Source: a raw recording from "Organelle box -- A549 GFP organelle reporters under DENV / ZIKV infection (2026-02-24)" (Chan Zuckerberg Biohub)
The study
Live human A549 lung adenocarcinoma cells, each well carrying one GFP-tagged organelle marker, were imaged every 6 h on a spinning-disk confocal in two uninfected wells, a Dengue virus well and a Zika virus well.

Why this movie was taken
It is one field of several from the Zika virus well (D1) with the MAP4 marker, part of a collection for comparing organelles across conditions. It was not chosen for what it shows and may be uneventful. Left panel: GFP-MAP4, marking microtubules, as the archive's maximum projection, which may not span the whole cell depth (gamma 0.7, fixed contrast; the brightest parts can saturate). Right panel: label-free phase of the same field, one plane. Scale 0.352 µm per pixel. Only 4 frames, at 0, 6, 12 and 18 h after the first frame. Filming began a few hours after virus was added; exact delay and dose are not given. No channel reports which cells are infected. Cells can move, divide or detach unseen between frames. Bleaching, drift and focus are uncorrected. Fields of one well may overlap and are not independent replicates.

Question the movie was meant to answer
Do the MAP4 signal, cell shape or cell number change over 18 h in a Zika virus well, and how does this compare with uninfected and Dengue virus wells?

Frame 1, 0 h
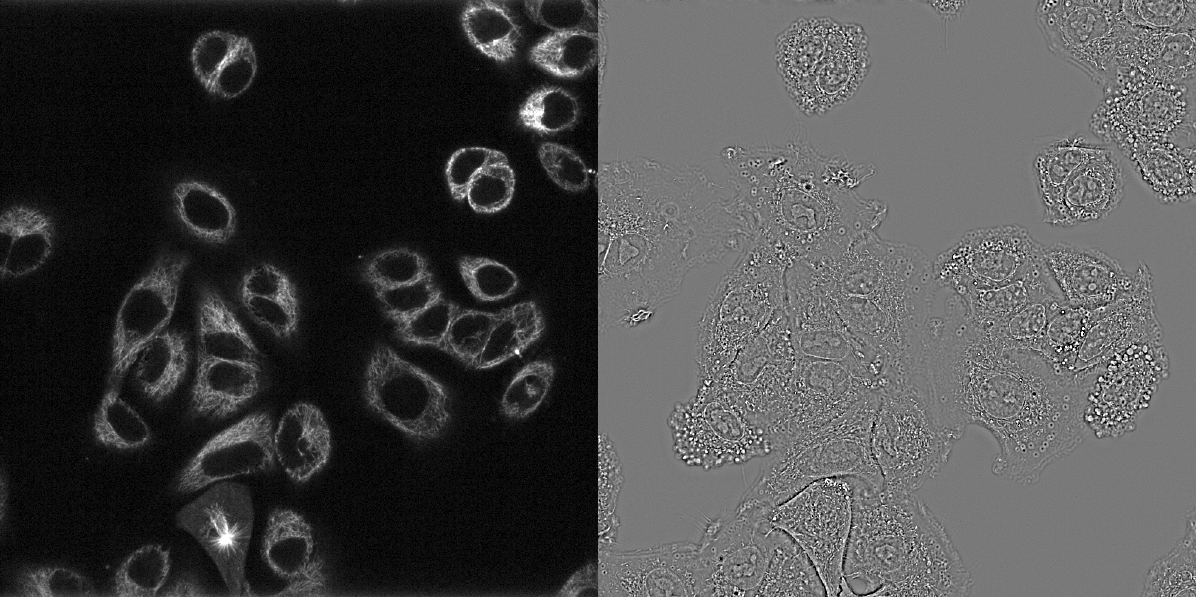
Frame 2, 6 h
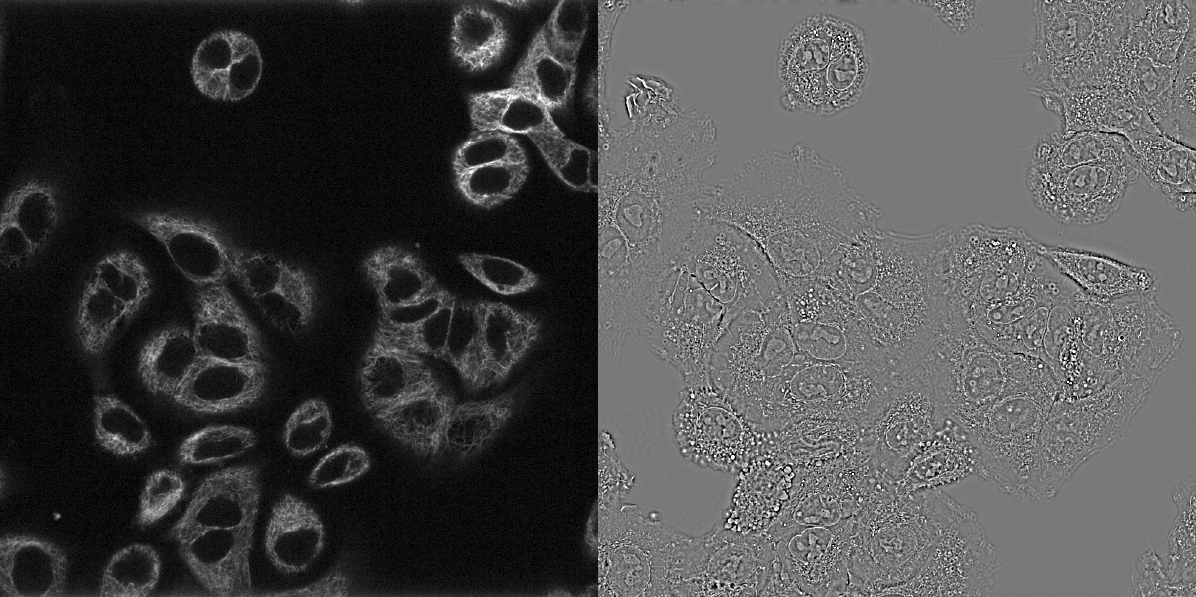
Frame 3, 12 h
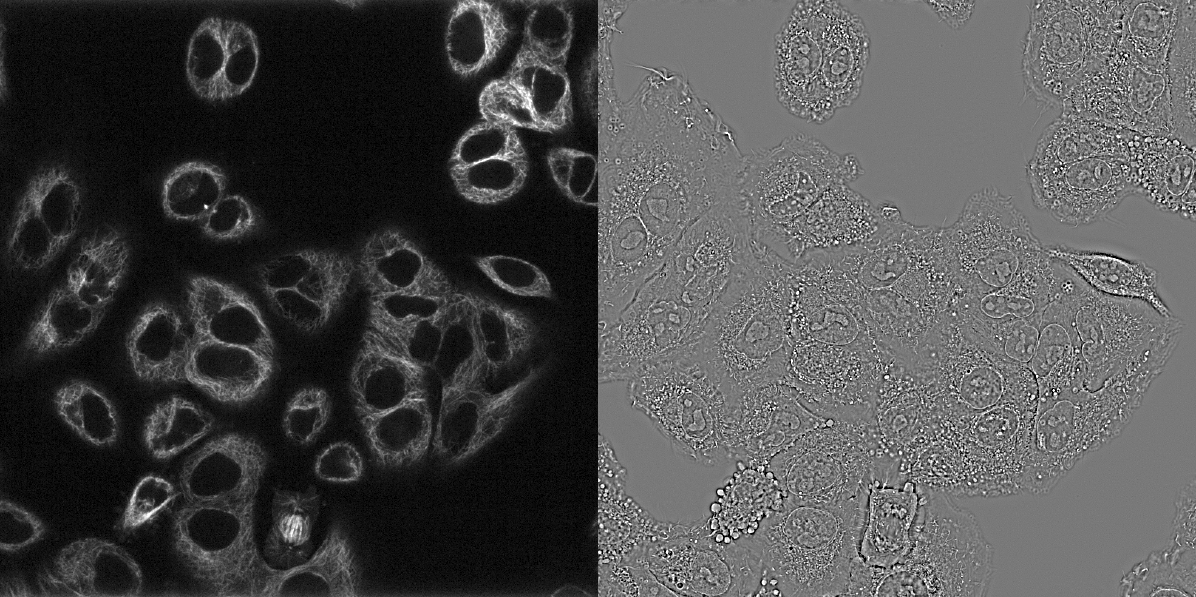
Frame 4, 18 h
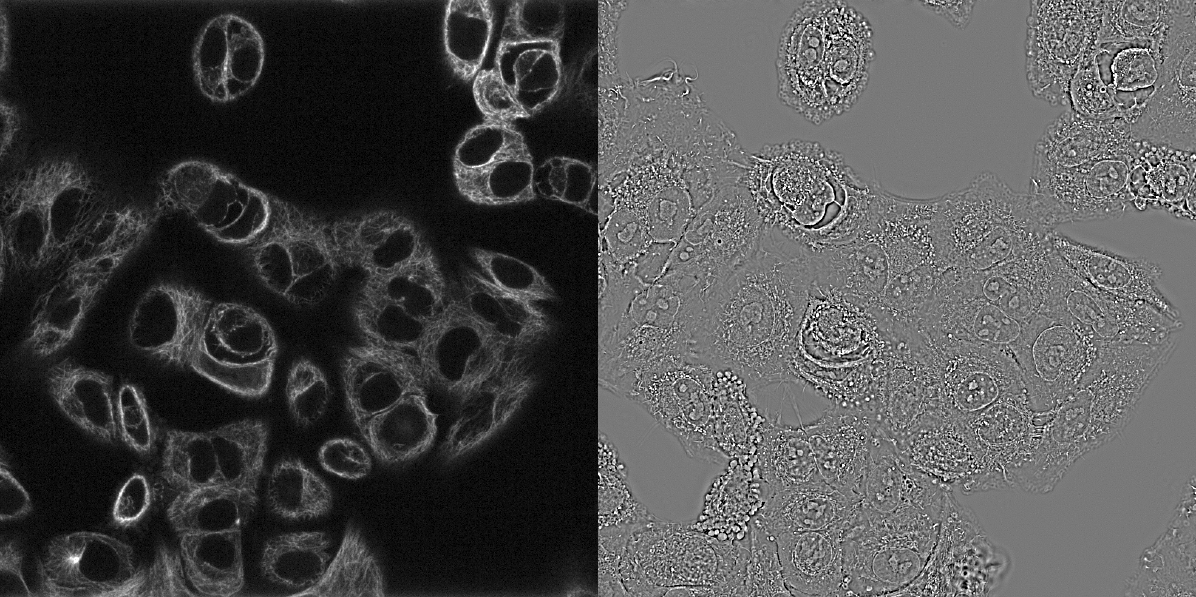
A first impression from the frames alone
Three separated sites acquire nested round bodies within one 6 h interval. At 18 h each site shows a MAP4-lined round body, a MAP4-poor crescent beside it and an outer MAP4-rich rim, with matching sharp curved borders in phase. None had this clear form at 12 h. Entosis leaves an inner cell in a vacuole and pushes the host cytoplasm into a crescent. Giant ER- or macropinosome-derived vacuoles could look similar. Near-simultaneous onset at sites not all in contact hints at a shared trigger (infection stage, density or medium change), but three events in one field could be chance.

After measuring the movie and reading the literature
Nested round cells appear in Zika-well field
In one field of a Zika-virus well, three places gained nested round bodies by 18 h, two of the three with clear fluid-like pockets, but whether one cell is really inside another and whether the virus matters were not tested, and a dengue field shows a similar structure.

The deciding tests could not be run: there is no membrane dye, z-stack, infection reporter or frame between 12 and 18 h. Enclosure of one cell by another, its mechanism and any role of virus are untested.

What is seen is real but uneven. At 18 h, 3 of 3 named sites show nested outlines absent in that form before. Only 2 of 3 have wide clear lumens beside a body and inside an outer MAP4 rim: the pair at the upper sheet margin (body about 23 µm) and the upper right (about 15 µm). In the centre the gaps are narrow and the broad crescent carries intermediate MAP4 signal. The pair body lacks a closed MAP4 outline. Onset is less abrupt than described: 2 of 3 sites had possible precursors at 12 h.

GFP is a maximum projection, so stacked cells can give nested rims. Projection does not readily explain the clear lumens in the single phase plane, but that plane cannot prove enclosure. Six-hour sampling may make staggered events look simultaneous.

My best inference is sporadic entosis-like engulfment, complete or partial. Adherent carcinoma cells do this without virus: 1.5-2% of A431 and MCF7 cells (PMC5624876), and division drives it in MCF7 and HCT116 (PMC5505699). Two rivals remain open. Cells may overlap with medium trapped between them: an uninfected field had such gaps at 12 h, gone by 18 h, and a failed first detector flagged mostly uninfected gaps. Or large vacuoles may press on a nucleus, which fits the dengue example well; Zika is reported to cause vacuoles in other cells.

The counts do not support a virus effect. By eye and unblinded, I counted 4 cases among about 115 nuclei in three Zika fields, 1 in one dengue field and 0 among about 72 in two uninfected fields. Fisher p is 0.30 for Zika and 0.18 for both viruses against uninfected. Zero of 72 still allows about 4%. Three of five events in one field has probability 0.21 by chance. Each virus has one well, density is unmatched and only 6 of 35 MAP4 fields were seen.

No paper accompanies the data and the record does not mention nested cells. Limited searches found no flavivirus-linked case. What is left as new is at most candidate examples of a known behaviour in A549. The archive's 3D volumes and predicted membrane channel could test enclosure, followed by a blind count over all 35 fields.

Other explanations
1. Overlapping or cupped neighbours with trapped medium, no full enclosure (about 28%). For: uninfected1_7 at 12 h has rounded cells with clear gaps that are gone at 18 h; GFP projection can stack cells. Against: at 2 of 3 sites the lumens have concave borders inside an outer MAP4 rim. Untested: z-stack.
2. Large intracellular vacuoles (swollen ER or macropinosomes) deforming a nucleus (about 15%). For: in DENV_3 the body looks like a nucleus with nucleoli between two clear pockets; ZIKV_5 has a lumen pressed on a nucleus. Against: the pair body also holds granular cytoplasm and some MAP4; one or two large pockets rather than many. Untested: ER or membrane stain.
3. Focus or display artefact (about 2%). Against: neighbours in focus, both channels agree.
Separate question, a shared trigger: 3 of 5 counted events in one field has probability 0.21 if events fall evenly over six fields, so none is needed.

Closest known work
Nearest opened: PMC5624876 (passages read), entosis at a constant 1.5-2% in adherent A431 and MCF7 without virus: rounded inner cell, vacuole, crescent host nucleus; 4 of 13 inner cells exited. Same general form; differs in cell line, and enclosure was proved there.
PMC5505699 (passages read): mitosis-driven entosis in adherent cells, constitutive in MCF7 and HCT116. Same: adherent carcinoma cells; differs: tracked by time-lapse, no virus, and no A549 result in the passages returned.
PMC8885815 (opened): reversible ROCK-dependent entrapment of MDA-MB-231 in RPE1 within hours; two cell types, no virus.
PMC9555206 (passages read): Zika-associated vacuoles in neural progenitors by EM; cites Monel 2017 (not opened) for vacuolization and paraptosis-like death. No nested cells in the passages read.
PMC9816111 (abstract only): entosis-like process in Pals1 mutant mice.
Left as new: at most candidate examples in MAP4-labelled A549 cells in virus wells. Searches on entosis or cell-in-cell with viruses returned no flavivirus case; the search was limited.

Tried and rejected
First lumen detector: 6 hits, 5 in uninfected fields and 1 in ZIKV_5, none at the known main-movie sites; hits were mostly gaps between cells. It failed its positive control, so no negative rests on it, but it shows clear gaps are common in uninfected wells. Edge detector: hits at the pair and upper right, not the centre, and also at mitotic cells. Ranking detector: recovered the three main sites and DENV_3 among many mitotic and blebbing cells, so counts are by eye and unblinded. Nucleus-proxy counts count enclosed dark holes, may include lumens, and are unstable in ZIKV_0 (30, 16, 43, 26), where the 6 h frame looks out of focus. Main versus the other two Zika fields gave p = 0.077, chosen after seeing the data. Uncounted as ambiguous: main right-edge cell, ZIKV_0 edge sites, a second ZIKV_5 site; counting them would raise the infected total and was not tested.

